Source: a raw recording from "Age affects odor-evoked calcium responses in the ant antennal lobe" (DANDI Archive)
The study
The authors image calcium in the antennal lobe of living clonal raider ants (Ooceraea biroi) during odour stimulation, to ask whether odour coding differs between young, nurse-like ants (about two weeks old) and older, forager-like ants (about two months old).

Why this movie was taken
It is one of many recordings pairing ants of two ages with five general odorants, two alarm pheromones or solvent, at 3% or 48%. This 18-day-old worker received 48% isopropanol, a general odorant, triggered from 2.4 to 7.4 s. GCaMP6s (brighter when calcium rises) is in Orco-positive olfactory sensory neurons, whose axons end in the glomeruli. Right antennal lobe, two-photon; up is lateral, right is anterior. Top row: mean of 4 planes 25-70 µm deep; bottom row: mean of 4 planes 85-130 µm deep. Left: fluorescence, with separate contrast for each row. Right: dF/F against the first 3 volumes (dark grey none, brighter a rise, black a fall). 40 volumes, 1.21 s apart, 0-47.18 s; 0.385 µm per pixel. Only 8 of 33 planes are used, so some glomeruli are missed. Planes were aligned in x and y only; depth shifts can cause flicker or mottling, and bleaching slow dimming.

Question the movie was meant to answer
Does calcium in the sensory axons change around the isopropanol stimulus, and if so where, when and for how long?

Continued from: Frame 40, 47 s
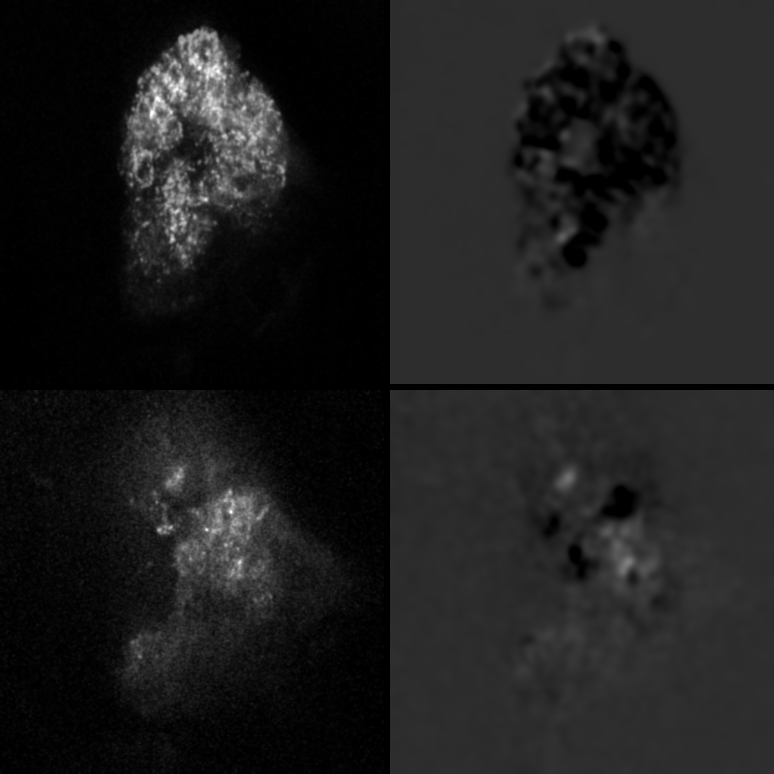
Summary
Orco-positive sensory neurons carry odour signals from the antenna into the antennal lobe's glomeruli. Receptor activation makes their axons fire, and calcium entering the terminals drives transmitter release and brightens GCaMP6s. Before the odour, the terminals outline glomeruli with little dF/F change. About 1 s after the 2.4 s trigger, a medial group of shallow terminals probably takes up calcium, and by 5 s a weaker rise spreads through most shallow glomeruli. It peaks near 8 s at about 20% and is gone by 17 to 19 s. The deep neuropil rises clearly from 5 s, more than doubles its brightness anteriorly, peaks near 10 s, after the trigger ends, and then decays slowly: to half its peak by about 22 to 24 s, a third above rest at 34 s and under 10% at 46 to 47 s. The posterior and medial-posterior deep territories rise with it. The lobe rocks in depth throughout, which reshapes individual foci, but the deep average does not follow the rocking. The shallow glomeruli also dim slowly by some 15 to 20%, with only a brief reversal at 39 s. Other recordings dim too, including one with no clear odour response, so bleaching probably explains most of it and inhibition is not shown.

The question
Yes, sensory-axon calcium probably rises with isopropanol in both layers. In the shallow layer it rises broadly from about 5 s to 17 to 19 s, and most strongly in a medial group that begins near 3.5 s and fades more slowly (5, 7, 13 and 22 s notes). In the deep layer it starts by 5 s, is strongest anteriorly, peaks near 10 s and lasts most of the recording (5, 6, 7, 13, 22, 34 and 46 s notes). A second isopropanol trial in the same ant shows the same broad shallow rise and the same slow deep rise, which argues against movement as the cause. An older ant given 3% alarm pheromone rocks as much without either rise, though it is not a matched control. The deep territories are not specific to isopropanol, because 3-hexanone drives them far more strongly in this ant. Another ant of the same age responds only weakly to isopropanol, so the size varies between animals. The exact end of the deep response is blurred by bleaching and depth offset. Without a solvent trial and with only 8 planes, these recordings cannot exclude a response to the air pulse, identify glomeruli or test age.

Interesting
1. The deep signal outlasts the pulse by tens of seconds. Its decay is far slower than the sensor's own fall after single impulses in mouse sensory neurons (time constant near 0.7 s, PMC5898788), so lingering odour, continued firing or slow calcium clearance probably sustains it and could prolong transmitter release. In flies, some sensory-axon responses also outlast the odour (PMC5960692), though most return to baseline within the 20 s recorded. I am fairly confident of the tail, but not of its cause. An odour-concentration sensor, antennal recordings and a calcium-independent reference label would help.

2. The shallow and deep terminals follow different courses: shallow signal peaks earlier and ends within about 12 s of the pulse, while deep signal builds more, peaks later and lingers. Stronger drive to deep receptors, or slower calcium clearance in their terminals, could explain this. I am moderately confident of the difference, which repeats in this ant's second trial, but less so of the medial group's early lead, which coincides with a depth shift and does not repeat there. Faster volumes across concentrations could test it.

3. The lobe shifts in depth around odour arrival. The ant may be moving its antennae or body in response, or the air pulse may disturb it mechanically, but similar steps recur near 27 and 39 s with no stimulus, so the timing could also be chance. I am fairly confident of the movement, but not of its cause. Repeated solvent and odour trials, with muscle recordings or video of the ant, could separate these explanations.

